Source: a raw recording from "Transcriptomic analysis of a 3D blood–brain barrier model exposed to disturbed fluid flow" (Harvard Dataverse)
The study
The authors build a bifurcating channel about 0.94 mm wide in a collagen-based hydrogel, lined with human brain endothelial cells (hCMEC/D3) and surrounded by smooth muscle cells and astrocytes. They ask how disturbed versus fully developed flow affects the endothelium, and test the role of lumican, a small matrix proteoglycan.

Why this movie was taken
It is one of a set of permeability recordings used to compare barrier function between treatments and flow regions. From the file name, the endothelial cells probably had lumican knocked down by siRNA, with purified lumican added to the gel (dose not in the file). After 24 h of flow, the live vessel is perfused with 4 kDa FITC-dextran at 10 µL/min (assay inferred from channel and timing). Grey is widefield fluorescence of the dextran; cells are unlabelled. 17 frames, about 30 s apart, 0 to 481 s; 4.88 µm per pixel, field 3.3 mm wide. Dye start time, flow direction and flow region are unknown. Widefield light mixes depths; contrast is fixed, with gamma 0.8. Frames are not registered, so any whole-field shift is likely device or stage movement.

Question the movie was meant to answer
How does dextran fluorescence inside and outside the lumen change, if at all, during perfusion?

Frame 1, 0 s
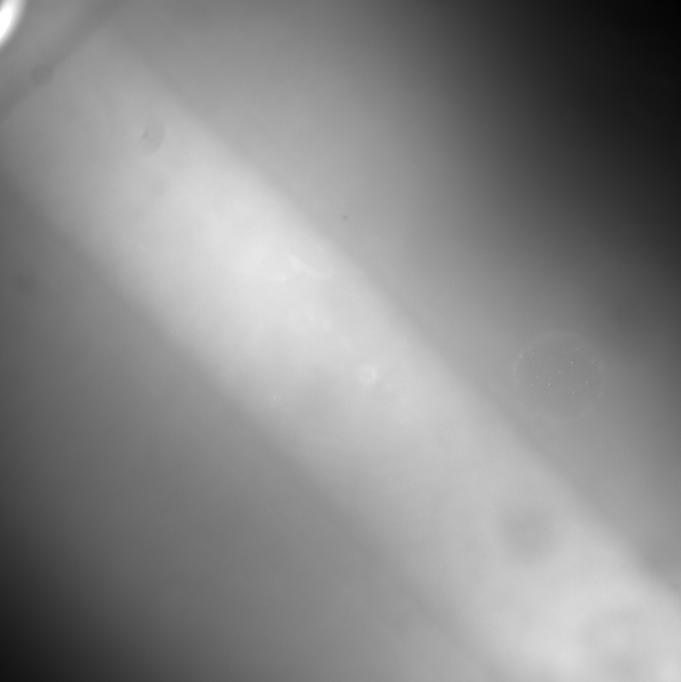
This engineered brain vessel is already full of tracer: FITC-dextran makes the straight lumen the brightest compartment, with a fairly sharp boundary along both walls. The wall should be a monolayer of hCMEC/D3 endothelial cells on a collagen-based gel containing smooth muscle cells and astrocytes, none of them labelled here. In brain endothelium, tight junctions containing claudin-5 and ZO-1 narrow the gaps between cells. A 4 kDa dextran is small enough to slip through imperfect junctions, then diffuse through the gel, so it tests paracellular tightness. Lumican binds collagen and can influence cell-matrix signalling; the experiment probably asks whether lumican supplied from the matrix changes the barrier when the endothelium makes less of its own.

The surrounding gel is not dark. Signal flanks the vessel on both sides and fades over roughly a millimetre, toward the far corners. Some dextran may already have crossed the wall, but a molecule this size would need most of an hour to diffuse that far, so the halo implies earlier loading, fluid-driven transport, or out-of-focus lumen light, which widefield cannot separate. One frame therefore cannot give permeability. The informative measure will be whether gel signal rises, or spreads outward, while lumen signal stays steady.

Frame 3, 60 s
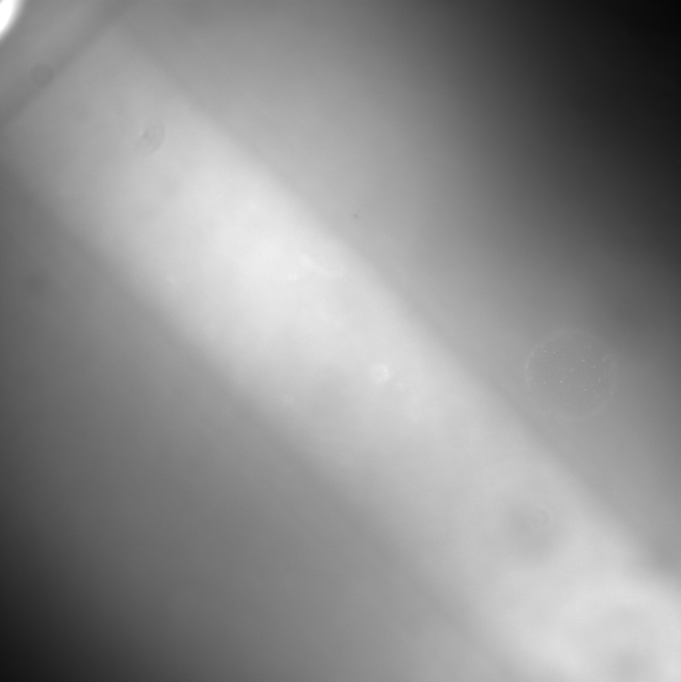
The lumen is still gaining dextran signal: over 60 s it brightens by about 4%, clearest in its already bright middle stretch. Incoming tracer is probably still replacing dye-free medium, so the driving concentration across the endothelium may not yet be steady. The same gel beside both walls brightens by about 4-5%, smoothly, with no plume or local breach. Because gel and lumen rise in nearly equal proportion, extra out-of-focus light from the brighter lumen could explain it as well as dextran seeping through endothelial junctions.

The vessel and a neighbouring speckled disc in the gel shift together by roughly 60 µm, so this is movement of the device, not wall dilation or migrating cells. On the flank the vessel approaches, the edge of the dark region retreats at least as far as the device moves, while the dark corner on the other flank stays nearly still. The outer fade therefore reflects the spread of dextran light around the vessel as well as uneven illumination. Permeability must be judged by following the same gel beside the wall, relative to the lumen.

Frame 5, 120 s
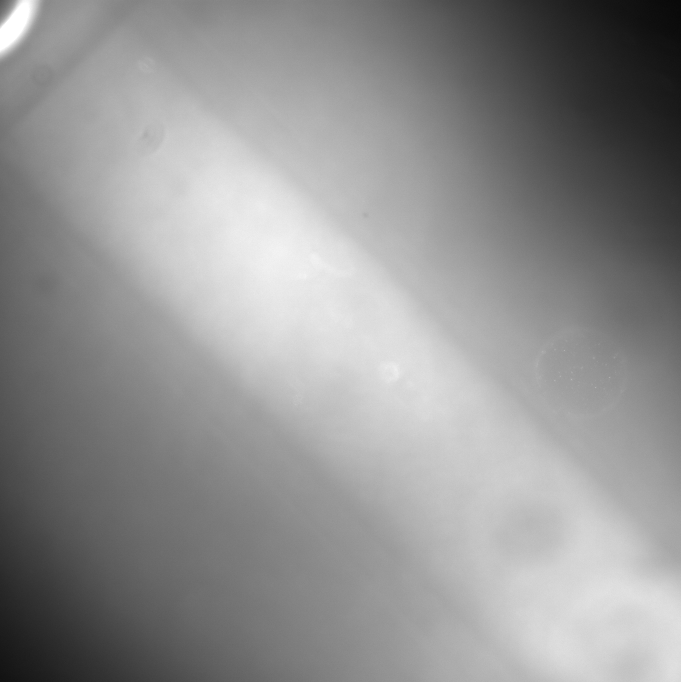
The vessel approaches a steady dextran supply, yet the gel keeps gaining: between 60 and 120 s the lumen brightens by only 1-2%, while the same gel beside either wall brightens by about 3%. Lumen haze alone should scale with the lumen, so the faster gain in gel hints that dextran is collecting outside the endothelium. The rise is broad and smooth, with no plume marking an open gap. In one minute, free 4 kDa dextran would diffuse only about 100 µm, so newly leaked tracer should form a narrow band along the wall. None appears, which fits gel that was already loaded and is still filling, or dye above and below the focal plane.

Small bright bodies appear in the lumen in single frames, while a curved patch and a ring-like body persist and travel with the vessel. At a nominal 10 µL/min, fluid should cross this field in roughly 15 s, so the transient bodies are probably detached cells or debris in flow, and the persistent ones are probably stuck to the wall. The device drifts another 50 µm or so.

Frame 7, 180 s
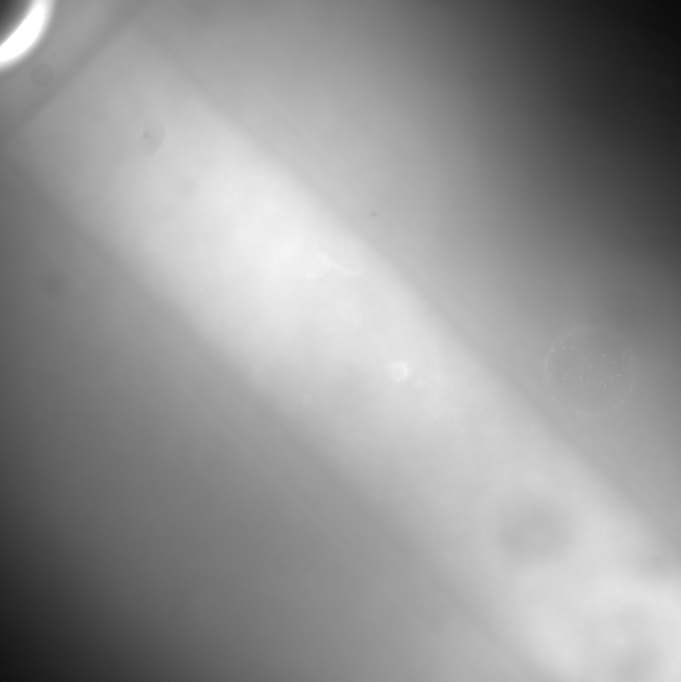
The gel outside the endothelium keeps filling with signal: between 120 and 180 s the same gel beside both walls brightens by nearly 3%, about twice the lumen's 1.5%, so the driving concentration is close to steady while the outside still climbs. The device has drifted another 45 µm or so, bringing the bright vessel closer to one flank's fixed positions, but the gain remains when the gel is followed as it moves. It also appears at fixed positions on the flank the vessel is leaving, where drift should dim it. Slow, diffuse dextran entry is therefore plausible. Dextran crossing since the start could have diffused roughly 200 µm by now, yet the gain extends beyond that with no band or local plume, so it does not look like a fresh front from one breach.

The ring-like body, curved patch and a small body near the opposite wall all keep their spacing as the device drifts, so they are probably attached. Wall shear at a nominal 10 µL/min should be only about 0.02 dyn/cm², too gentle to dislodge even loosely held cells or debris easily.

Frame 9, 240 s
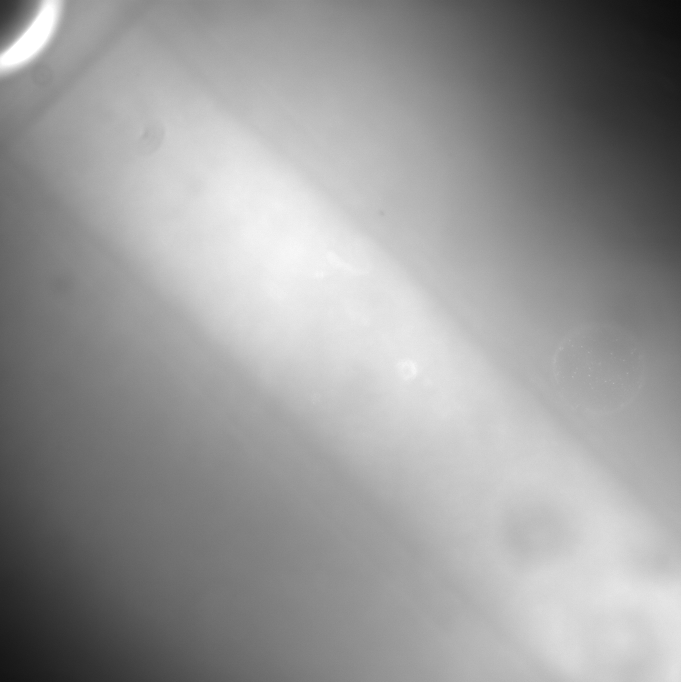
Perfusion is visibly carrying loose material through the vessel while the surrounding gel goes on brightening. At 210 s, three bright bodies appear in the lumen, and all are gone by 240 s. They measure roughly 0.13-0.17 mm along the vessel axis, and the broadest contains stripes parallel to the axis, which resembles motion during the exposure. At the few tenths of a millimetre per second expected for 10 µL/min, an 80 ms exposure should blur a body by only about 0.02-0.04 mm. Either these bodies passed at 1-2 mm/s, faster than the nominal flow, or they are genuinely elongated clumps. An intact cell excluding dextran should look dark against the tracer, so these are probably dying cells that took up dye, autofluorescent debris or dye aggregates. The attached ring and curved patch remain at 240 s.

Lumen signal rises only about 1%, while the same gel on both flanks gains about 2-3%, without a front or plume. The near side of the speckled disc, within diffusive reach of dextran crossing since the start, is about 14% brighter than at 0 s. That fits slow dextran entry into the gel, although lumen haze must contribute.

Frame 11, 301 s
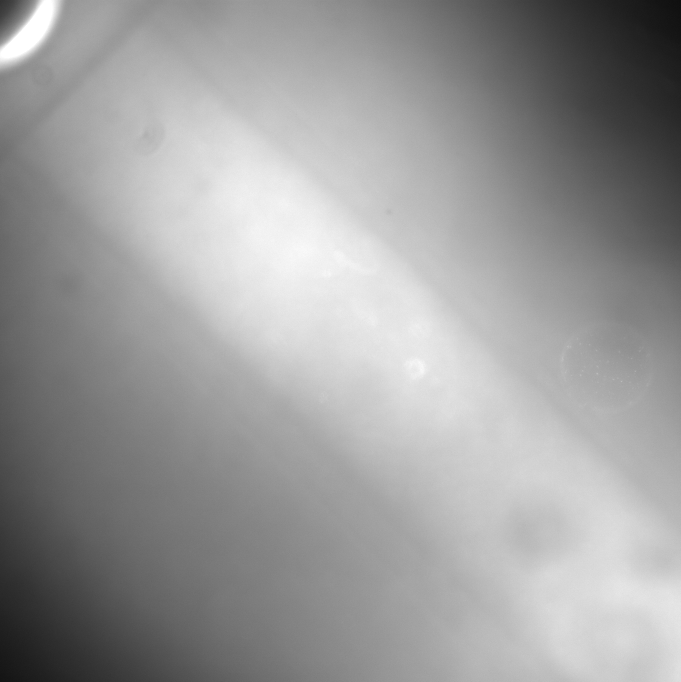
After five minutes the gel outside the endothelium is still gaining dextran signal: between 240 and 301 s it brightens by about 1-2% beside both walls, against less than 1% in the lumen. Since the start, the gel near the wall has gained about 15% and the lumen about 9%. No front, plume or narrow band marks a local gap.

A gain this size is plausible for this cell line. Cultured hCMEC/D3 monolayers pass 4 kDa dextran at about 0.7 × 10⁻³ cm/min, or 1.2 × 10⁻⁵ cm/s (PMC3623852), because their junctions carry little claudin-5 and restrict tracers only moderately (PMC7449095). At that permeability, dextran crossing in 300 s would equal a layer of lumen fluid about 35 µm thick; spread over roughly 300 µm of gel, it would average about 12% of lumen concentration, enough to notice. The brightening is thus compatible with ordinary paracellular leak, but lumen haze prevents converting it to a permeability, and it cannot show whether lumican changed junctional tightness.

The ring and curved patch remain attached, drifting with the gel disc by another 35-40 µm. A faint body appears near the ring at 301 s, probably passing debris, though one frame cannot tell.

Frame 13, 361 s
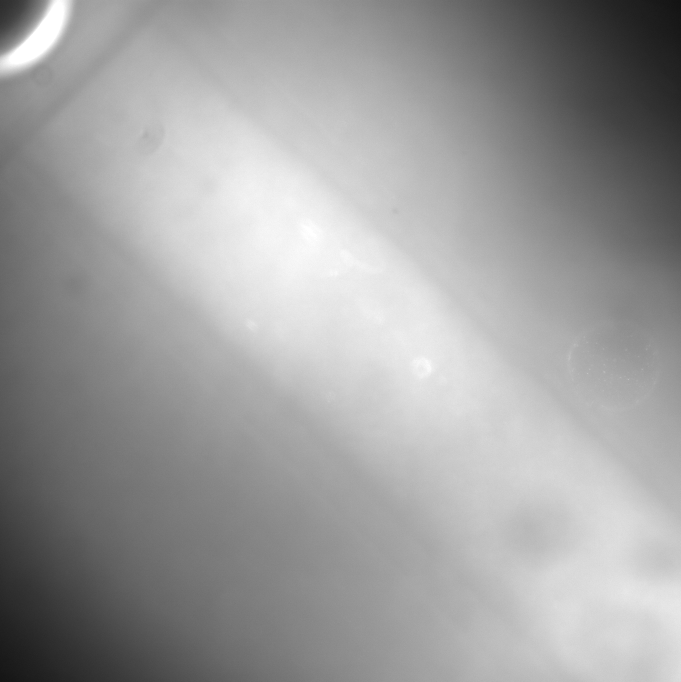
Steady flow keeps renewing the dextran while the gel outside the endothelium continues to brighten: between 301 and 361 s the lumen gains about 1% and the same gel beside either wall about 2%, again without a front or plume. A near-level lumen says little about tightness. Fluid nominally crosses this field in roughly 15 s, so even at the 10⁻⁵ cm/s reported for this cell line the lumen would lose under 1% of its dextran in transit. Leak must be judged by accumulation in the gel, and that is rising faster than the lumen, so dextran is probably collecting there.

The faint body near the ring is gone by 331 s, supporting passing debris. Two bodies seen at 361 s differ in shape: one farther from the wall is slightly drawn out along the vessel, while one nearer the opposite wall is smaller. Laminar flow slowing toward the wall could contribute to this, though their sizes and depths may simply differ. The attached ring drifts with the gel disc by another 30-40 µm.

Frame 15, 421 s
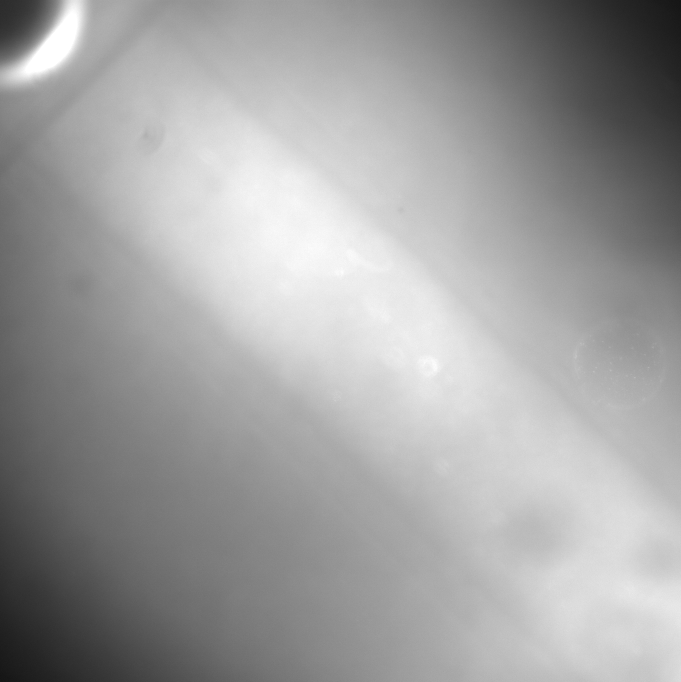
At seven minutes the gel outside the endothelium is still brightening, though more slowly: between 361 and 421 s it gains about 1-2% beside both walls, against under 1% in the lumen. The rise stays smooth, with no front, plume or widening band, so it points to diffuse dextran entry or out-of-focus dye, not one open gap.

Flow still clears loose material: both bodies seen at 361 s are gone by 391 s, and other faint ones appear at 421 s, including one beside the ring. The ring and curved patch stay attached, drifting with the gel disc by another 30-40 µm.

Past the edge that crosses the end of the visible vessel, a dark-centred object with a bright rim, about 0.6 mm across, advances some 70 µm relative to the gel, mostly between 391 and 421 s. It had slipped back by a similar distance between 240 and 271 s, so it moves to and fro without growing. It is probably a gas bubble that excludes dextran and refracts light at its edge, not tracer escaping. A bubble in the connecting fluid could respond to or alter local pressure and flow, but its depth is unknown, and no barrier response is visible. The small ring it covers stays fixed in the image while the device drifts, so it is probably optical dirt.

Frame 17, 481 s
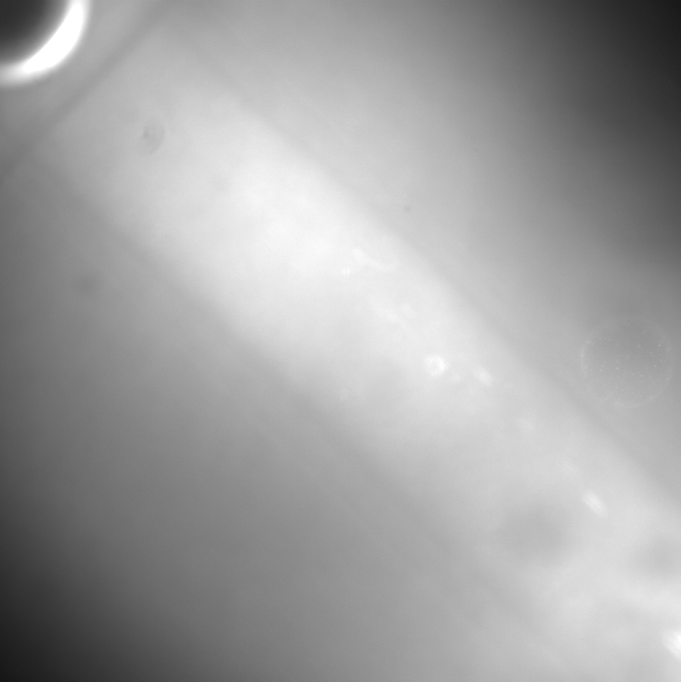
The vessel ends the recording filled with dextran and surrounded by gel brighter than at the start. In the last minute both nearly level off: the lumen gains about 0.2% and the nearby gel under 1%. Over the whole recording, the same lumen tissue brightens by about 11% and the gel beside either wall by roughly 20%, so signal outside the endothelium has risen faster than the dextran driving it. No front or plume appears, which makes a large local breach unlikely, while diffuse paracellular seepage is plausible. The gain is similar from 50 to 500 µm from the wall, although tracer crossing only since the start could have diffused barely 0.4 mm, so earlier-loaded gel or dye above and below the vessel probably contributes. This movie alone cannot tell whether lumican tightened the barrier. The vessel and gel drift another 30-35 µm, so a real permeability value would also need correction for uneven illumination.

Flow still carries loose material. A bright body at the curved patch at 451 s is gone by 481 s, when several others appear, some drawn out along the vessel axis; one farther along the vessel resembles a body already there at 451 s. The ring and patch stay attached. The probable bubble stops advancing through the gel and may be lodged; the vessel shows no response.

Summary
This vessel should work as a brain endothelial tube whose junctions restrict passage of perfused dextran into the collagen gel. FITC-dextran already fills the lumen at 0 s, so loading began before recording. Following the same tissue, lumen signal rises about 11%, half of it in the first 120 s, so flow soon supplies a nearly constant driving concentration. Gel beside both walls brightens in every interval, by roughly 20% overall, slowing toward the end. The gain is smooth and broad, with no plume or sharp front through 481 s.

Published hCMEC/D3 monolayers pass 4 kDa dextran at about 1.2 × 10⁻⁵ cm/s (PMC3623852), enough to make several minutes of leak noticeable, so this brightening is compatible with ordinary paracellular seepage.

Vessel and gel drift together about 0.33 mm and rotate by nearly 2°. The probable bubble past the vessel's end keeps a diameter near 0.6 mm; it advances at 60-240 s, slips back at 240-271 s, then advances again to 421 s. The small ring it covers stays fixed in the image, so it is probably optical dirt, not a cell.

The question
Largely answered for fluorescence, not for permeability. Lumen signal rises about 6% by 120 s and 11% by 481 s; nearby gel rises about 8%, then roughly 20%. Drift cannot explain this: gel on the flank the vessel approaches brightens even when followed as it moves away from the best-lit area, and fixed positions on the flank the vessel leaves brighten by about 8% where drift should dim them. Haze from the lumen should rise only as much as the lumen, so the larger gel gain on the approached flank probably includes dextran outside the lumen. On the other flank, allowing for uneven light could shrink the gain to about the lumen's, so haze alone could suffice there. The gain is similar from 50 to 500 µm from the wall, unlike a fresh diffusion front, which suggests gel loaded earlier or dye at other depths. Lamp drift and the missing dye-free baseline still prevent a permeability value. Two nearly drift-free recordings in this dataset, one labelled as the same treatment and one knockdown alone, show the same pattern over 10 minutes: lumen up 7-8%, nearby gel up 22-36%. A large local breach looks unlikely; diffuse leak is probable. Without untreated controls, nothing follows about lumican's effect.

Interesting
1. Loose bodies pass repeatedly, with several in the lumen at 481 s. Some are 0.13-0.17 mm long with axial stripes; as motion during an 80 ms exposure this implies 1-2 mm/s, several times the nominal flow, so either flow is faster than assumed or the clumps are elongated. Lumican loss might weaken endothelial adhesion and cause shedding, but debris or dye aggregates fit equally well. Confidence is low. Faster imaging, viability dyes and effluent cell counts, compared with controls, would test this.

2. The ring-like body and curved patch keep their spacing throughout (0 to 481 s), so attachment is fairly certain. The ring is roughly 0.1 mm wide, too large for one typical endothelial cell, and it brightens somewhat more than the lumen beside it; it could be a cell cluster taking up dye, a wall defect or trapped debris. Nuclear, PECAM-1 and claudin-5 staining with confocal imaging would tell, and show whether junctions nearby are disrupted.

3. The speckled disc, about 0.4 mm across, moves with the gel beside the vessel, and its near side brightens by about 22%, much like the surrounding gel. It could be an aggregate of astrocytes or smooth muscle cells, or a non-living inclusion; confidence is low. GFAP and smooth muscle actin staining would identify it.

